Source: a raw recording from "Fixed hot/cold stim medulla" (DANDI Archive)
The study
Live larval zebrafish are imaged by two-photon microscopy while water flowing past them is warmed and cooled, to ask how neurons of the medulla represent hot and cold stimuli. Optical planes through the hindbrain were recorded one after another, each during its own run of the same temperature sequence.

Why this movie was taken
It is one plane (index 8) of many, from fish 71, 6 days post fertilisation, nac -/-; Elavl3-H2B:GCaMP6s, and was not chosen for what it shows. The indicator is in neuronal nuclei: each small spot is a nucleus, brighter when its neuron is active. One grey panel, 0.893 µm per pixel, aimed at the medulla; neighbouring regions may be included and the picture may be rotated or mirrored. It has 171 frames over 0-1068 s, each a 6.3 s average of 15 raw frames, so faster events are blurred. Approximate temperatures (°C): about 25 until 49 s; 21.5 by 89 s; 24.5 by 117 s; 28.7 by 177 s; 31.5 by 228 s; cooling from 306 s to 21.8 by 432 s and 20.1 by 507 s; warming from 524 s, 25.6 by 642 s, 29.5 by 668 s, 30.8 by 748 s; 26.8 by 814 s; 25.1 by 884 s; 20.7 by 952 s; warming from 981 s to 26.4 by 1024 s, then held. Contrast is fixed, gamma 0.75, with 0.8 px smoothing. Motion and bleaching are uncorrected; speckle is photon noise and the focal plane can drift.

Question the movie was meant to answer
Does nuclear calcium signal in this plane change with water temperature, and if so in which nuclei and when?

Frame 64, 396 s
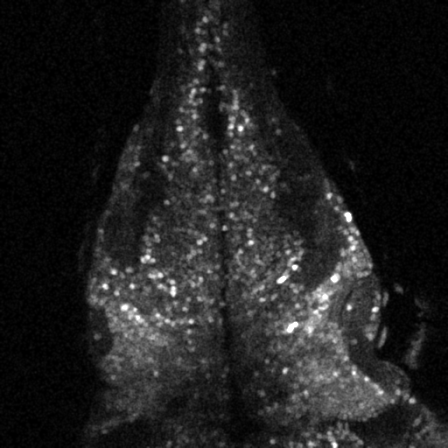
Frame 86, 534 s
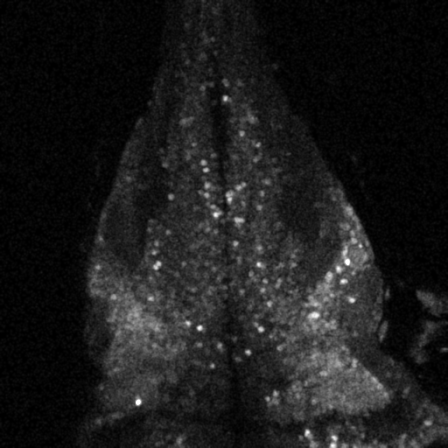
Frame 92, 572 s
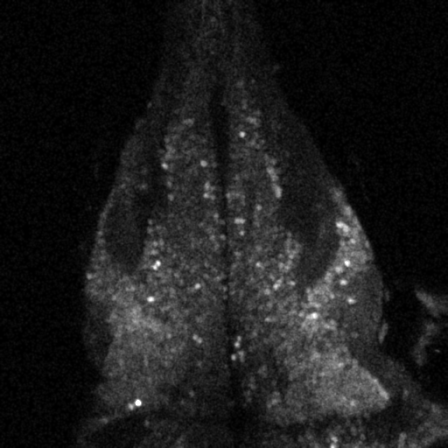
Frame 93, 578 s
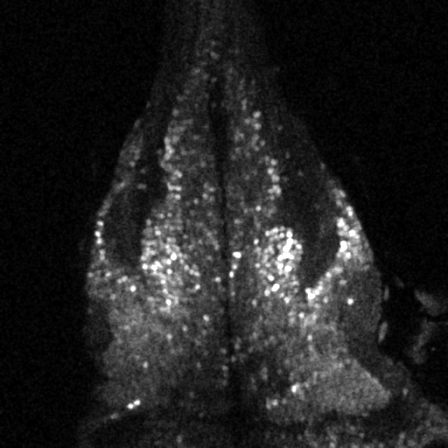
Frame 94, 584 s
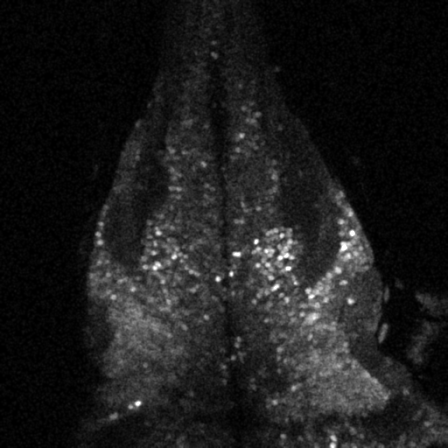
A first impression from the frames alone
A one-sided nuclear pair is bright only while the water cools from hot, in both hot cycles. Seen: the pair is among the brightest cells at 333, 364 and 396 s and is lost from the same place by 427 s. It is bright again in the same place at 792-880 s and no longer stands out by 905 s. It is not conspicuous at 25-94 s, when the same depth is in view and the water cools from 25 to 21.5 °C. Inference: these cells could signal recent heat, warm-range cooling, or warmth within about 25-31 °C, and they switch off below about 24-25 °C. This is a different profile from the neuropil-bordering warm strips and from the cold band, and it repeats. The main caveat is that this depth is in view only after the hot plateau begins to relax, so the heating phase is not sampled and a plain warm cell cannot be excluded.

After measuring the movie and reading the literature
Hindbrain pair probably marks warmth, focus shift misleads
Two bright hindbrain nuclei in one baby zebrafish really do go dark near 25 °C in both of two coolings, but they seemed to light up only during cooling because the image plane had moved away from them while the water was heating, so they are probably ordinary warm-responsive cells.

The test this claim most needs, the pair at its own depth during heating, could not be run: 0 of 2 heating phases show it. What can be tested separates one biological event from one optical event.

The plane shifts in depth through the temperature sequence. The pair's depth is in view at about frames 3-18, 52-85 and 122-159; at hot depth the neighbourhood matches it at only 0.17-0.19. In both cycles the pair appears as the structure returns, so 'only while cooling' is not supported.

The switch-off is real in 2 of 2 cycles, for one pair in one fish. With the pair masked, surrounding structure stays matched while the ratio falls from 3.2 to 1.6 over frames 64-67, and from about 3.4 to 1.4-1.6 over frames 132-145. It crosses 2.35 at 25.1 and 25.2 °C, although programmed cooling differs about fivefold; the 2.7 level agrees less well. This favours temperature level over cooling rate.

In fish 95 a similarly placed cluster is bright in steady 32 °C water in both cycles, and dark after cooling. That weakens a cooling-only reading, if these are the same kind of cell, which is inferred. Several measurements do not fit a pure level signal. The fish-95 rise is confounded by depth, and its heating response was 3.36 at 31.4 °C in one cycle but 1.40 at 31.1 °C in the next. The fish-71 pair is bright at 12 s and flickers at 20-21.6 °C.

The pair is not clearly one-sided: two dimmer left nuclei near the mirror position rise in the same windows, though their traces correlate only 0.63-0.71 with it. Nor is it unique: 29 of 396 nuclei follow it at r>0.7, pair included, against 0-1 in 11 circular shifts.

Near 25 °C at similar depth, brightness is higher after heat than before, 2.54 against 1.42 here and 4.47 against 1.39 in fish 95. Slow decay, temperature error or residual depth mismatch could explain this.

Could data handling create the result? There is no projection. The single uncorrected plane produced the apparent onset. Averaging 15 frames blurs timing to 6.3 s, and fixed contrast clips up to 46 of 90 pixels, hiding plateau shape; neither would create two offsets with neighbours unchanged. The excerpt covers nearly the whole run.

The record has no results. The nearest paper opened, PMC13121368, does not test medullary warmth tuning. I conclude: probably sustained warm cells seen through a moving plane, with history dependence open.

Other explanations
1. Recent-heat, slowly building or persistent signal on top of warmth tuning, about 25%. For: brighter after heat than before at about 25 °C and similar depth, 2.54 (frames 139-142, 25.3 °C) against 1.42 (frames 5-8, 25.1 °C), match 0.91; fish 95, 4.47 at 25.1 °C against 1.39 at 24.7 °C, match 0.80. Another fish-95 window at 25.1 °C before heat gave 1.09, but its depth match was only 0.23, so it is not a test. Fish 95 grows during the second hot hold (2.1 at 672 s to 4.8 at 697 s, match 0.27-0.38) and lags in fast cooling (3.65 at 22.2 °C, against 3.84 at 25.0 °C in slow cooling; match 0.32 and 0.58). Against: the fish-71 difference is worth about 0.5 °C on a steep curve; temperatures are approximate; fast and slow cooling curves nearly overlap in fish 71; slow nuclear-indicator decay or residual depth error could do the same.
2. Cooling-direction or warm-range cooling cell, about 8%. Against: full brightness in very slow cooling, similar cells bright in steady heat in fish 95, pair dim while cooling from 25 to 21.5 °C. Not excluded for this pair, never seen in heating.
3. Whole effect is focus drift, about 2%. It accounts for both onsets but not the two offsets at matched depth.
4. True left-right specialisation: weakened by 2 left nuclei in the plane and left cells in 2 other movies, but their traces correlate only 0.63-0.71 with the pair, and one stays at 2.27 at frames 143-145 when the pair is falling, so they are not proven homologues.

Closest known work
Nearest paper opened: PMC13121368 (passages only), whole-brain activity mapping in larval zebrafish. Same: larval zebrafish, calcium-based activity mapping including the hindbrain. Differs: acoustic startle and habituation, with temperature mentioned only through a cited preoptic role in homeostatic navigation; it is not a test of this finding. Not opened, abstract only: PMC10624821, Drosophila second-order thermosensory neurons whose ON transients ignore direction and absolute temperature; a contrast. From memory, untested: published brain-wide heat-response work in larval zebrafish with heat-ON and heat-OFF hindbrain types; my guess at an id, PMC6078804, is not in the open collection. Left as possibly new, if anything: the off point near 25 °C and the before/after-heat difference; both are small and unproven.

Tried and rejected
Whole-structure depth references were partly affected by activity at the skin edge, so a local match with the pair masked was added. A single match value does not give the direction or size of a depth error. Plane 9 could not supply the right-hand pair during heating. The plane-9 left trace has other peaks near 60-90 s and 980 s in the cold, with neighbouring cold-active cells visible. Comparing cooling-rate effects across fish was inconclusive. Left-right correlation of 0.89 with fixed pixels fell to 0.63-0.71 with a looser 5x5 maximum. The 2.7 level crossed at 25.47 °C in cycle one and at 25.91 and 25.63 °C in cycle two, a poorer agreement than the lower levels. First registration call failed on an argument and was rerun. No new test was run for this revision; the remaining call was kept for filing. Missing tests: volumetric depth correction, unclipped raw traces, and holds at 25-28 °C approached from both directions.

